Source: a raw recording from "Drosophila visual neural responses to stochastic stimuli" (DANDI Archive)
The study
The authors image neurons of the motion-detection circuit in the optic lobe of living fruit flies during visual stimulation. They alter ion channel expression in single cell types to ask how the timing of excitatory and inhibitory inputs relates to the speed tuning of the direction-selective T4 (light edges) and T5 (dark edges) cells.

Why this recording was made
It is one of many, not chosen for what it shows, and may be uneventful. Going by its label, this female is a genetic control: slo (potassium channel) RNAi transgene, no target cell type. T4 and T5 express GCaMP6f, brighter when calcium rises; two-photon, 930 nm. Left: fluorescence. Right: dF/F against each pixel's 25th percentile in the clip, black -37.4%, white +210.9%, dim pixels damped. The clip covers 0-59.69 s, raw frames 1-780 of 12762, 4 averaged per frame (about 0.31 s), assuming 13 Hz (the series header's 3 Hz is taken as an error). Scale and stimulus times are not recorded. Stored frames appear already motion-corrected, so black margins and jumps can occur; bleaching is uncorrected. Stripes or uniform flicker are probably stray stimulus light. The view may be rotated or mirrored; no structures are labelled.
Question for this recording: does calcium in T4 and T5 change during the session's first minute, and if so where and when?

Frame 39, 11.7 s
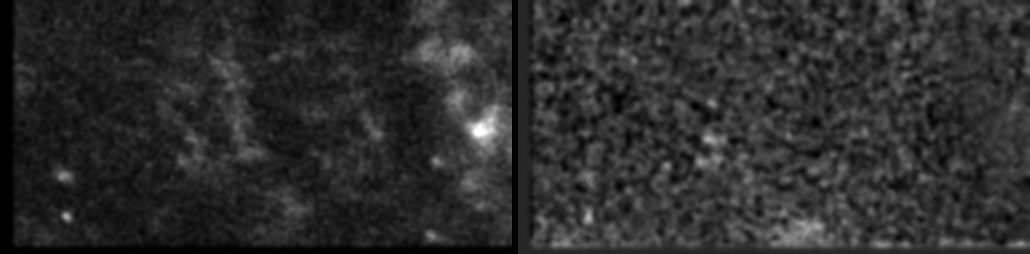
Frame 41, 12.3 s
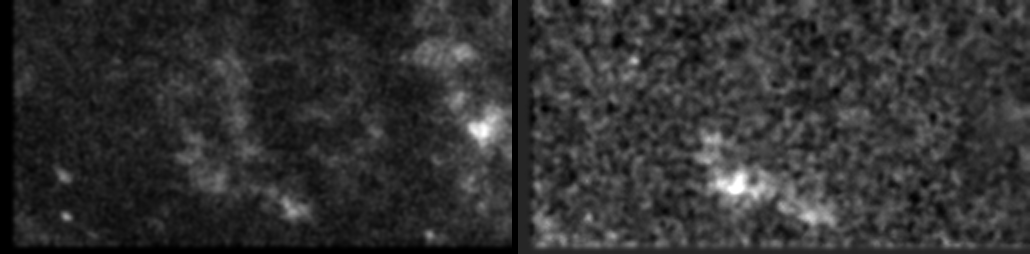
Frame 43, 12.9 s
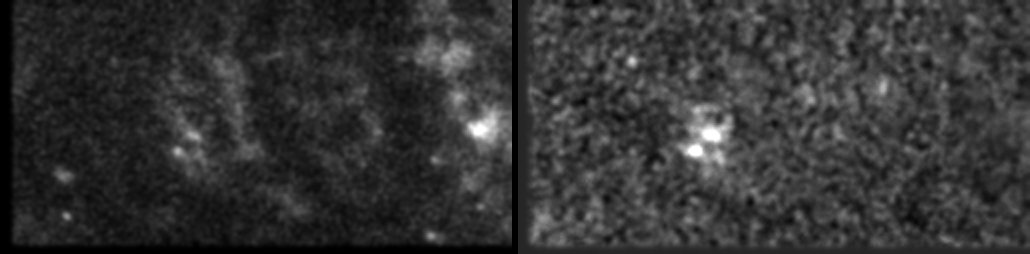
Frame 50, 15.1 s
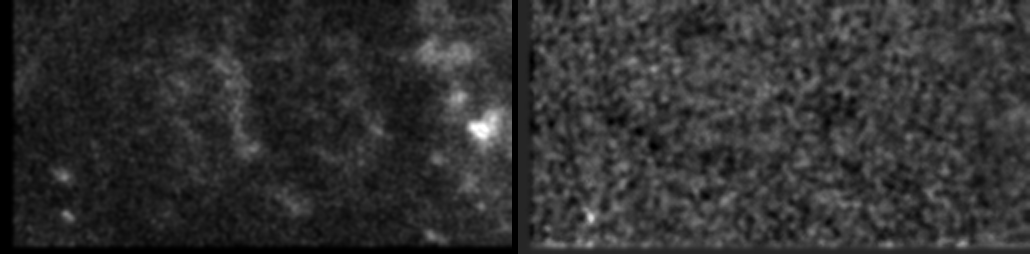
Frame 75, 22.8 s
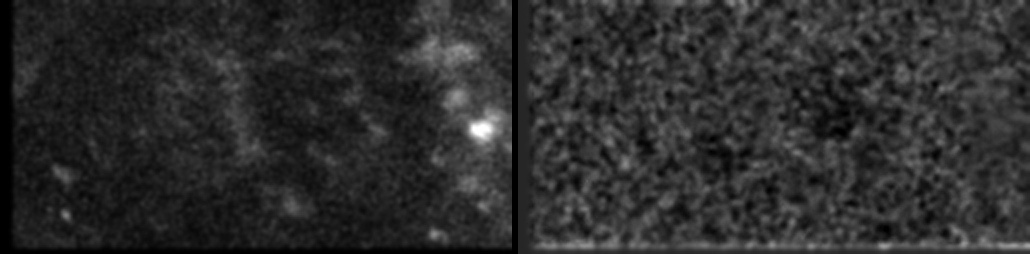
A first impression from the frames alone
Candidate responses fall late in the first brightening and dimming ramps but early in the second of each. Frames: the first brightening starts near 9 s and activity follows at 11.7-13.2 s, late in the ramp. The second starts near 32.6 s and activity begins at 32.9-33.2 s, almost at once. The weak dimming candidates show the same pairing: 24.0-24.9 s is late in a fall that began near 20 s, and 46.2-46.8 s is at the start of a fall. Inference: if each ramp is an edge steadily covering or uncovering the screen, an off-centre receptive field would be reached late from one side and early from the other. That supports reversed directions independently of the path in the tissue, and raises the standing of the dimming candidates as dark-edge (T5) responses. Movement accompanies both dimming candidates, so this rests on timing alone.

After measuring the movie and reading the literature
Fly motion cells reveal edges reversing direction
In six of six flies, at least one of two timing measures shows motion-detecting neurons lighting up in a wave that crosses the tissue one way during a first brightening and the opposite way during a second, as expected if an unrecorded light edge swept the screen and later swept back; the matching dark-edge waves are clear in four of six flies but not in the fly first examined.

Not shown first. No stimulus log exists, the source paper could not be opened, only one minute is supplied, and one of the two weak dimming signals in the main movie failed its test. The cause (a screen edge) and the cell types are therefore inferred.

T4 and T5 cells form a map of visual space, so an edge crossing the screen should send a calcium wave across tissue, and a reversed edge should reverse the wave. The first reader inferred this from timing alone. In the main movie activity peaks at 12.3 s, late in the first brightening, and at 33.85 s, early in the second (ramps 8.3-13.1 and 32.8-33.7 s). Glow is a poor clock: its ramps differ between flies and include the response.

Tissue order is the better test. In the main movie the first wave climbs the image and the second descends (band rho -0.98 and 0.87; none of 53 overlapping off-event windows reached 0.8). Brightening order reverses in 5 of 6 flies by bands and in 5 of 6 by plane fit; each fly passes at least one, four pass both. Early sites become late ones in 3 of 6 flies (rho about -0.9; shift-null p 0.018, 0.066, 0.005), while block correlation is weak or not significant in the other three. Across six flies the two medians sum to 45.6-46.7 s.

Dark edges are less secure. Dimming order reverses and follows the preceding light wave in 4 of 6 flies. It does not in other5, whose two dimming waves run the same way, nor fully in the main movie: the 46 s signal is ordered (0.92) but small and sensitive to window choice, and the 24 s signal is unordered (0.36). Dimming medians are unrelated across flies (r=-0.15). A fibre that stays bright in later dark periods contaminates the main movie.

Processing is unlikely to create this. Order survives without my registration in 5 of 6 flies (other4's first wave weakens to 0.49), and a 77 ms frame scan cannot make reversing waves lasting about a second. Averaging four frames does leave the main movie's second wave only three samples long. Focus change remains possible for the 24 s signal.

The biology is ordinary. The nearest opened paper, PMC13211874, starts T4/T5 sessions with ON and OFF edges in four directions, and retinotopic T4/T5 edge responses are published. What remains is practical: the archive's missing opening sequence can probably be read back from the neurons.

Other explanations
1. Both brightening edges move the same way and clock error makes the phase difference. Against: order reverses in tissue in 6 of 6 flies by at least one measure. About 2%.
2. The two edges move along different but not opposite axes. Less likely: gradients 164-178 deg apart in 5 of 6 flies. About 6%; screen direction not recorded.
3. Full-field flicker. Predicts synchrony; peaks instead move across bands over roughly 0.7-3 s. About 1%.
4. Movement or focus. other3 has large jumps at about 11.4 and 35 s, but order is the same with and without my registration in 5 of 6 flies. About 1% for brightenings; about 35% for the main movie's 24 s signal.
5. Processing. Four-frame averaging (0.31 s) coarsens timing: the main movie's second wave spans only three time samples (33.5, 33.8, 34.2 s). Line scanning within a 77 ms frame cannot give waves this long or reverse them. The stored motion correction could add false local changes but not opposite orders on one schedule in several flies. The 60 s excerpt allows only one pass per direction and polarity, so repeatability within a fly is untested. The dF/F panel was not used; signals came from the fluorescence panel with the shared floor removed or bands detrended.

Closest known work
Nearest: PMC13211874 (passages read). Its T4/T5 recordings always started with ON and OFF edges moving in four directions at 20 deg/s, used to select T4 and T5 terminals. Same: edges at session start, polarity and direction used to sort responses. Differs: known stimuli, axon terminals, another lab. What is left as new: only that the unlogged sequence of this archive can be read back from the calcium.
PMC8769539 (passages read): retinotopic T4/T5 maps and receptive-field centres from ON/OFF edges and other stimuli; makes reversed waves expected. Differs: stimuli known.
PMC5582866 (passages read): columnar retinotopic optic lobe; T4/T5 direction selectivity with ON and OFF edges. Differs: no reversed-wave timing in the passages read.
PMC5047565 (passages read): topographic maps of T4/T5 terminals to gratings. Differs: gratings, not edges.
PMC8371135 (passages read): T5 input receptive fields; background only.

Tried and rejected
Glow ramp fits as a clock: inconsistent across flies and contaminated by neural signal.
Block timing in the main movie: 9 shared blocks, p=0.29, no evidence alone.
Across-fly dimming medians: r=-0.15; later dark-period signals spread those windows.
Main movie's thin fibre: bright at 30-32.4 s (117) and 48.7-53 s (164) against 17 at 13-20 s, but not in the 3-8 s dark period (37); correlates with glow (-0.60) and margin shift (-0.45). Sustained dark response or focus change, unresolved.
Band-order test: the axis was chosen per fly after seeing the maps, and off-event windows overlap, so its null fractions are descriptive, not formal p values.

